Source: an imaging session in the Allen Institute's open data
# One step too close: two ways of taking a reward in motor cortex, and one noradrenergic burst for both

A thirsty mouse earned 65 drops of water by using one neuron in its motor cortex to pull a spout toward its mouth. Nine steps of the spout earned a drop. On 27 occasions the spout took at least one step more, probably about 0.7 mm, and that small accident changed the response of a fifth of the recorded neurons. Eighteen otherwise mostly quiet cells switched on for about three seconds. The neuron driving the spout lost two thirds of its usual response to drinking.

Noradrenergic axons running between the same cells gave the same burst at both kinds of reward. They also gave smaller bursts every few seconds when there was no reward, and they remained active when the mouse stopped succeeding. In this patch of cortex the neurons registered the physical details of an action, while the noradrenergic input seemed mainly to register that the animal was acting, most strongly when it drank.

## The circuit and the task

Layer 2/3 of motor cortex combines input from sensory cortex and thalamus and passes it to the deeper cells that command movement. Its noradrenaline comes from the locus coeruleus, a small brainstem nucleus. Other work shows that these axons follow arousal and movement across wide areas of cortex (Collins and colleagues, eLife, 2023). They can also signal errors of prediction, both sensory (Jordan and Keller, eLife, 2023) and about reward (Su and colleagues, Nature, 2026). That makes them candidates for telling cortex when to learn.

Here a six-month-old female mouse carried a red calcium indicator, jRGECO1a, in cortical neurons and a green one, jGCaMP8s, in locus coeruleus axons. Both were imaged for 14 minutes in a field half a millimetre wide, 197 µm deep in primary motor cortex. In all, 265 neurons could be followed, a sample that favours active cells. Activity is given as percentage change in fluorescence, an indirect measure of firing. The axon signal is pooled over many fibres, and its size is approximate.

Each trial began with a tone. Whenever one chosen cell, the conditioned neuron, grew brighter than a threshold, the spout stepped closer. If it arrived within ten seconds, the next lick released water. Licks registered only when the spout was within reach, from about its seventh step. In the published version of this task each step is 685 µm, and mice typically raise the conditioned neuron's activity within tens of trials (Daie and colleagues, bioRxiv, 2026).

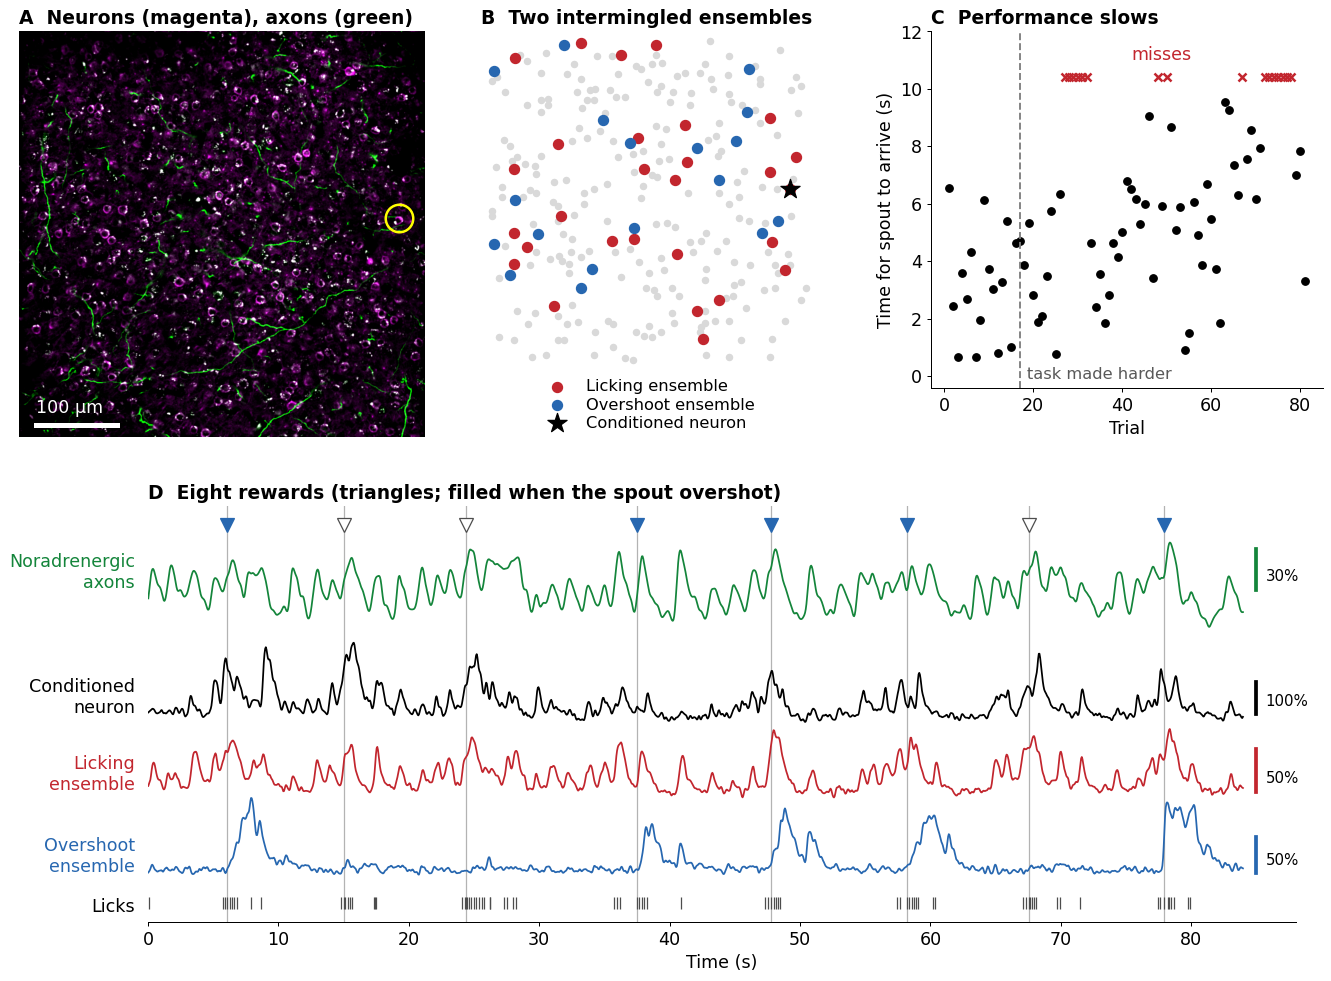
This mouse succeeded on 65 of 81 trials, including the first 16, but it did not improve. Around trial 17 the spout was made 40% less sensitive to the neuron. The median time to arrival grew from 3.2 s before that change to 6.1 s in the last part of the session (panel C). The neuron's resting fluorescence also faded by a fifth against a fixed threshold, so some of the slowing was probably optical.

## 1. The conditioned neuron belongs to a ready-made licking ensemble

Most neurons were quiet. The median cell gave about three detectable calcium transients a minute, and only 3% of cells were active at any moment. Their activity changed mostly during drinking: 73 cells (28%) rose after reward and 42 (16%) fell, where chance would give one or two of each. Only eight rose at the start of a trial. The excited cells peaked in a repeatable order, mostly between 0.3 and 1.8 s after the water.

The conditioned neuron was the fourth most active cell, at 19 transients a minute. It rose and fell with 27 partners scattered across the whole field (panels B and D). Their mean pairwise correlation was 0.29, against 0.01 among neurons generally. This group peaked 0.4 s after reward and also rose when the mouse licked without getting new water, so I call it the licking ensemble.

The conditioned neuron did most of its firing when firing could not move the spout. On successful trials it averaged 23% above baseline while the spout was under its control and 97% in the two seconds after reward. About 70% of its activity fell outside the periods of control.

This session did not create the partnership, although earlier training might have. Four of the partners were also monitored for three minutes beforehand, and their correlation with the conditioned neuron was 0.52 then and 0.49 during the task. Nor did the neuron's activity during control climb across successful trials (rank correlation −0.01).

A likely explanation is that the mouse drove the spout with an existing pattern of mouth or face movement, which recruits this cell along with its partners. A strategy that worked from the first trial may have left little to learn.

## 2. One extra step switches on a second ensemble

The spout did not always stop at its ninth step. Its position was not recorded, but the pulses that mark its steps could continue until the mouse licked. If the conditioned neuron was firing hard and the lick came slightly late, typically 0.17 s after arrival instead of 0.09 s, the spout overshot.

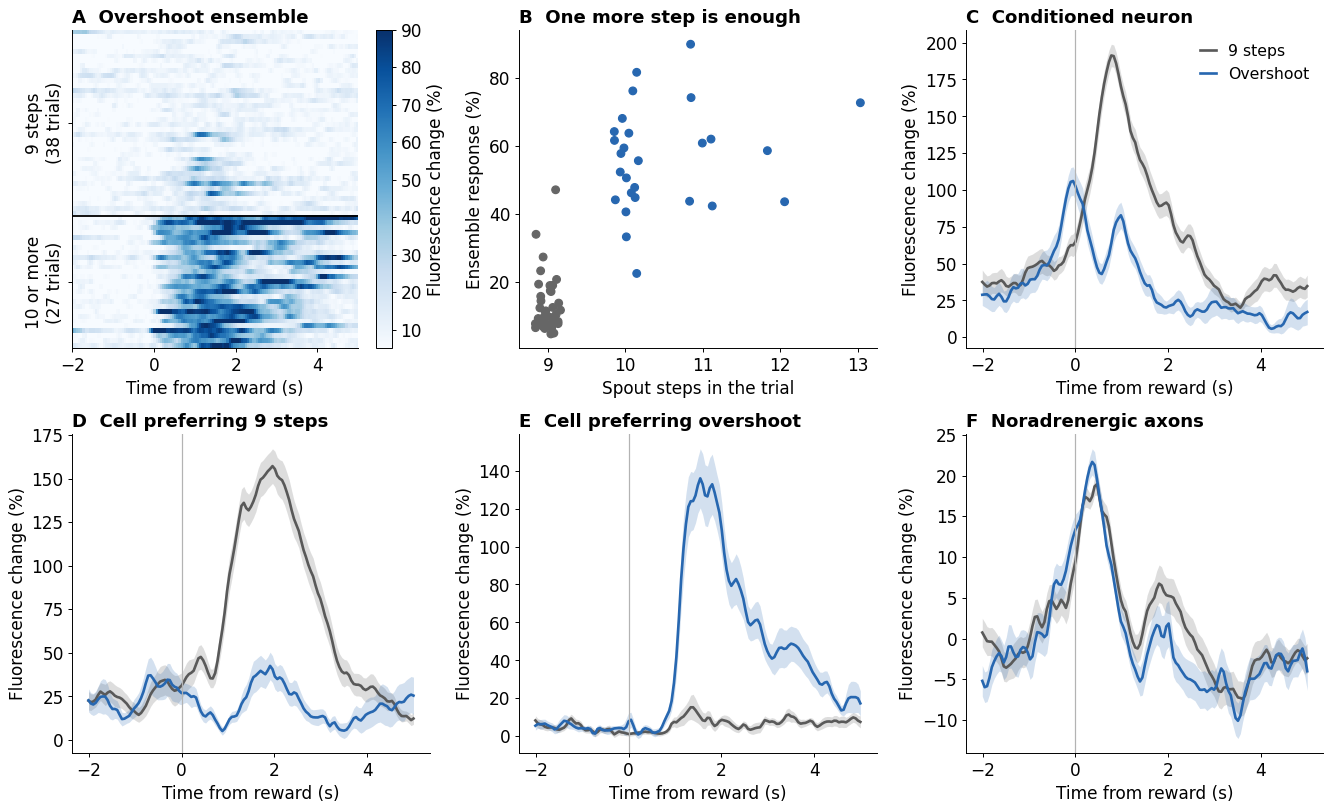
A second group of 18 neurons responded almost only on those trials (panels A and B). It switched on after 26 of the 27 overshoots and after 2 of the 38 ordinary arrivals, with mean activity of 56% and 13% respectively. One extra step gave nearly the whole effect: 54%, against 62% for two steps. Cells picked out from the first half of the session alone separated the two kinds of trial almost perfectly across the 26 later rewards.

This overshoot ensemble began to rise about 0.2 s after the tenth step. The rewarded lick typically followed that step by only 0.05 s, so either could have been the trigger. The cells came on in two waves. Nine reached half their peak within 0.15 to 0.36 s, and the other nine between 0.7 and 1.3 s. The order held across separate sets of trials (rank correlation 0.94). Activity lasted about three seconds and was largely gone a second after the spout withdrew. The members were no closer together than cells drawn at random, and they were mixed in among the licking ensemble.

The late lick does not explain the response, because the difference was just as large among trials that all had a late lick. The mouse licked about 5.5 times in the first second either way. In the following second it licked less after an overshoot, 1.3 times against 2.3, but the ensemble's response remained after allowing for the number of licks. The surrounding tissue changed by 3% where the cell bodies changed by 44%, and the brain moved about as much as usual. Population activity 0.5 to 1.5 s before reward gave no hint of whether the ensemble would switch on.

A sharp boundary in space, a short delay and an end on withdrawal all suggest touch. In the published task the spout arrives only about 1 mm from the mouth and carries a pole that the whiskers can feel. My guess is that at the tenth step the spout or its mounting meets the lip, jaw or whiskers, and the mouse changes how it drinks. The first wave would then reflect the contact and the second the adjustment. Motor cortex neurons are known to distinguish the direction of a lick (Mayrhofer and colleagues, Neuron, 2019), so sensitivity to spout position is plausible. Contact itself was not observed here.

## 3. The overshoot turns down the neuron that caused it

In all, 38 neurons were more active after an overshoot and 14 were less active. Shuffled trials gave fewer than one such cell on average. The conditioned neuron was the second most reduced cell in the field (panel C). From 0.5 to 2.5 s after reward it averaged 120% on ordinary trials and 41% after an overshoot, a gap that the small difference in licking did not explain.

This reverses its behaviour a moment earlier. As the spout arrived, the neuron was more active on overshoot trials, 91% against 61%, which is partly why the spout overshot. Fatigue is an unlikely cause of the reversal, because on ordinary trials strong firing at arrival did not predict weak firing afterwards (rank correlation −0.04).

The neuron took part of its ensemble with it. Over the same two seconds, seven of its 27 partners were also clearly less active after an overshoot, several by half or more, while three were more active. These changes largely cancelled, so the partners' average barely moved, from 30% to 27%.

The licking ensemble therefore seems to have two sources of drive. One is common to its members and accompanies licking. The other acts during drinking, depends on where the spout sits and differs from cell to cell. The overshoot ensemble might suppress some members through local inhibitory cells, or a nearer spout might simply call for a shorter reach of the tongue. This session cannot separate the two.

The effect fed back on the task. A new trial could not start until the conditioned neuron fell quiet, and after an overshoot the next trial came 1.1 s sooner.

## 4. Two cells mark the end of the first lick bout in opposite ways

The first fast run of licks ended a median of 0.9 s after reward. Three cells with large responses came on at about that time. One reached half its peak at 1.0 s and strongly preferred ordinary trials, 135% against 29% (panel D). Another, 160 µm away and part of the overshoot ensemble's second wave, reached half its peak at 1.1 s and did the opposite, 9% against 101% (panel E). The third rose at 0.8 s and responded equally to both, 56% and 52%.

Either of the first two cells alone ranked an ordinary trial and an overshoot trial correctly at least 94% of the time. Both came on later when licking ran longer (rank correlations about 0.5), whereas the third cell's timing had no clear link to the last lick. The pair may therefore belong to whatever follows licking, such as swallowing or resetting the jaw. If so, a single stage of drinking engages different cells for different spout positions.

A few other cells were active almost continuously and paused for drinking. One dimmed by 15% on average and on 56 of the 65 rewards. The tissue around it did not dim, which suggests real inhibition or loss of drive.

## 5. The noradrenergic axons burst together every few seconds

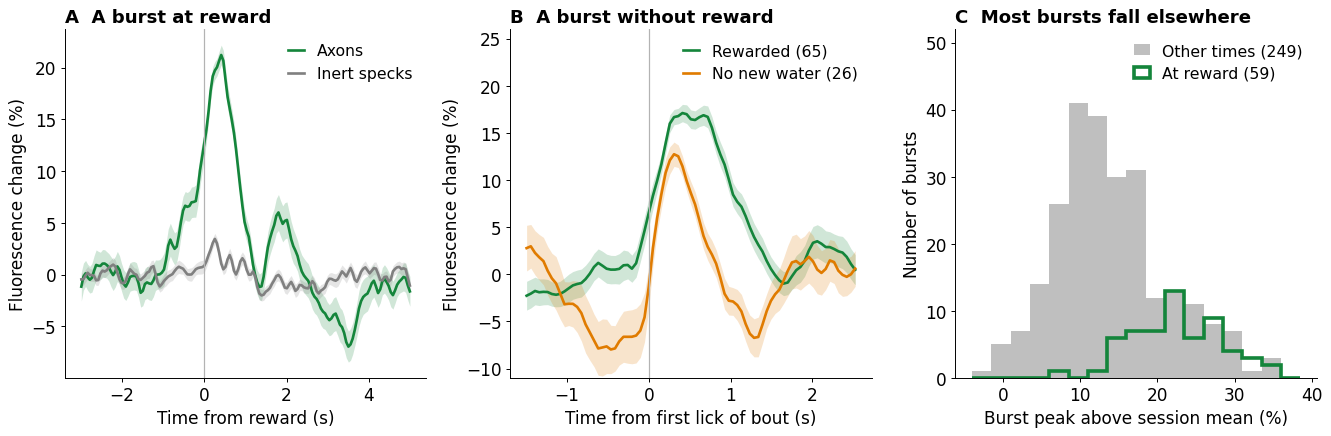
The axons brightened at 64 of the 65 rewards. They peaked 21% above their earlier level, 0.4 s after the water, and were back at baseline by 1.3 s (panel A). A small second rise followed near 2 s and a dip near 3.5 s. They also rose by about 7% at the start of trials that followed a success, when the tone sounded and the spout withdrew.

Movement of the tissue is unlikely to account for this. Inert fluorescent specks in the same image changed about a tenth as much on average, and two thirds of the reward response remained after removing everything that varied with shifts of the image. Light leaking from the red neurons could explain only about 3% of it.

Reward accounted for a minority of the axons' activity. They produced about 300 bursts, of which measurement noise might explain 25. A typical burst lasted 0.9 s and came 2.5 s after the last. Only 59 coincided with reward (panel C). These were larger on average, peaking 23% above the session mean against 14% for other bursts during work, but the two ranges overlapped widely.

The bursts covered the field. Axons in its left and right halves correlated at 0.87, and all 26 stretches of axon that could be measured separately rose at reward. The two longest fibres, about 300 µm apart, agreed with each other nearly as well as each agreed with itself along its length (0.48, against 0.50 and 0.63). Synchronous firing in the locus coeruleus would produce this, although some of the fibres could be branches of one cell. Either way, the two intermingled ensembles probably receive much the same noradrenaline signal.

## 6. The axons burst with action, and more strongly when it brings water

The burst at reward often began before there was any water. On 29 trials the mouse started licking at least 0.3 s early, and the axons were already up 15% just before delivery. On 20 trials where the first lick released the water, they were up only 2%.

Lick bouts that brought no new water, mostly in the seconds after an earlier reward, also came with a burst (panel B). It started from a lower level, peaked about three quarters as high and ended sooner. Over the first second the axons were less than half as far above their session mean as at rewarded bouts. These bouts were also shorter, typically two to four licks against eight or nine, so the larger burst at reward could reflect the water, the longer drinking or both.

The reward burst carried little news about how the water had been won. It averaged 17% after an overshoot and 16% after an ordinary arrival, while the cortex was dividing so sharply (panel F of the second figure). Only the small second rise was weaker after an overshoot, when the mouse also licked less. The burst did not grow with the length of the wait (rank correlation −0.07), and no response was detectable when a trial timed out. Larger bursts were not followed by better trials.

The axons tracked the local circuit closely. Their correlation with the licking ensemble was 0.58, and it was just as strong while the mouse was still waiting for the spout. Around bursts during that wait, the spout's speed doubled from 0.8 to 1.8 steps a second. On held-out stretches of the recording, tones, rewards and the licks that reached the spout predicted 16% of the variation in axon activity. Small movements of the brain, a stand-in for body movement, predicted about 30%. The cortical neurons predicted 56%.

Probably a common command launches each bout of movement and excites both motor cortex and the locus coeruleus. The axon signal led the ensemble by about 0.1 s, but the two indicators differ in speed, so this does not show which fires first. None of this excludes a reward prediction error, since water was never withheld after a successful arrival and lick. It does suggest that noradrenaline reaches these cells during attempts as well as at successes.

## 7. During lapses the ensemble drops out and the axons carry on

Thirteen of the 16 misses came in two unbroken runs, of six and seven trials. In the cores of these lapses, lasting 45 and 81 s, the conditioned neuron fell from 24 transients a minute to 2. Some such fall is inevitable, since a quiet neuron is what makes a miss. But its partners fell quiet too, while the 214 neurons outside the identified groups kept their average activity. The pattern of change across cells was much the same in both lapses (correlation 0.80), which suggests a recurring state.

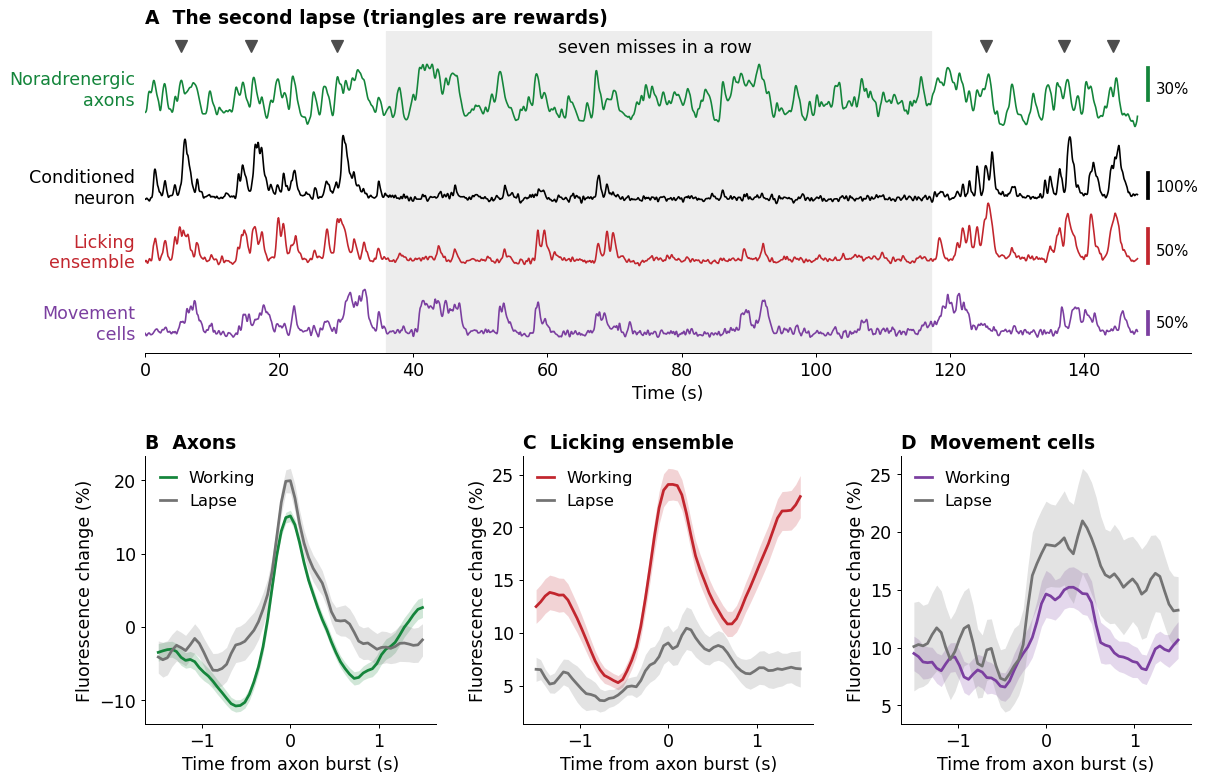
One might expect noradrenergic input to fade when an animal stops working. Here the axons' mean fluorescence stayed within about 3% of its level in the surrounding working periods, in both lapses. Bursts became less frequent, 14 a minute instead of 23, largely because those at reward were missing. They were no smaller than the bursts between rewards (panels A and B).

What changed most was the cortical activity that came with each burst. While the mouse worked, the licking ensemble rose by 16% with a burst. During lapses it rose by 5% (panel C). Five other neurons, which followed movements of the brain and so presumably of the body, kept responding in both states, by 7% and 9% (panel D).

Both lapses ended with a long axon burst and a bout of movement, after which the ensemble resumed. Yet at least two similar episodes during the second lapse did not restore performance. A long noradrenergic burst was thus not enough to bring the ensemble back. The mouse seems to have stayed awake and fidgeted now and then, while it stopped making the particular movement that drove the spout.

## What this session adds

These are observations from one field in one mouse, with two lapses and no direct view of the face or pupil. Calcium in axons is also not the same as transmitter release. Within those limits, the cortex and its noradrenergic input worked at very different levels of detail. Neighbouring neurons distinguished spout positions probably less than a millimetre apart, and seemed to distinguish task movements from other movements. The axons burst for all of them, more strongly at reward but alike for the two spout positions.

If such bursts help a mouse learn to control one neuron, my guess is that they supply the timing, and that the local pattern of activity decides which cells change. There is also a practical lesson. Nearly a third of the trial-to-trial variation in this population's response to reward, which would otherwise look random, went with whether the spout had overshot.

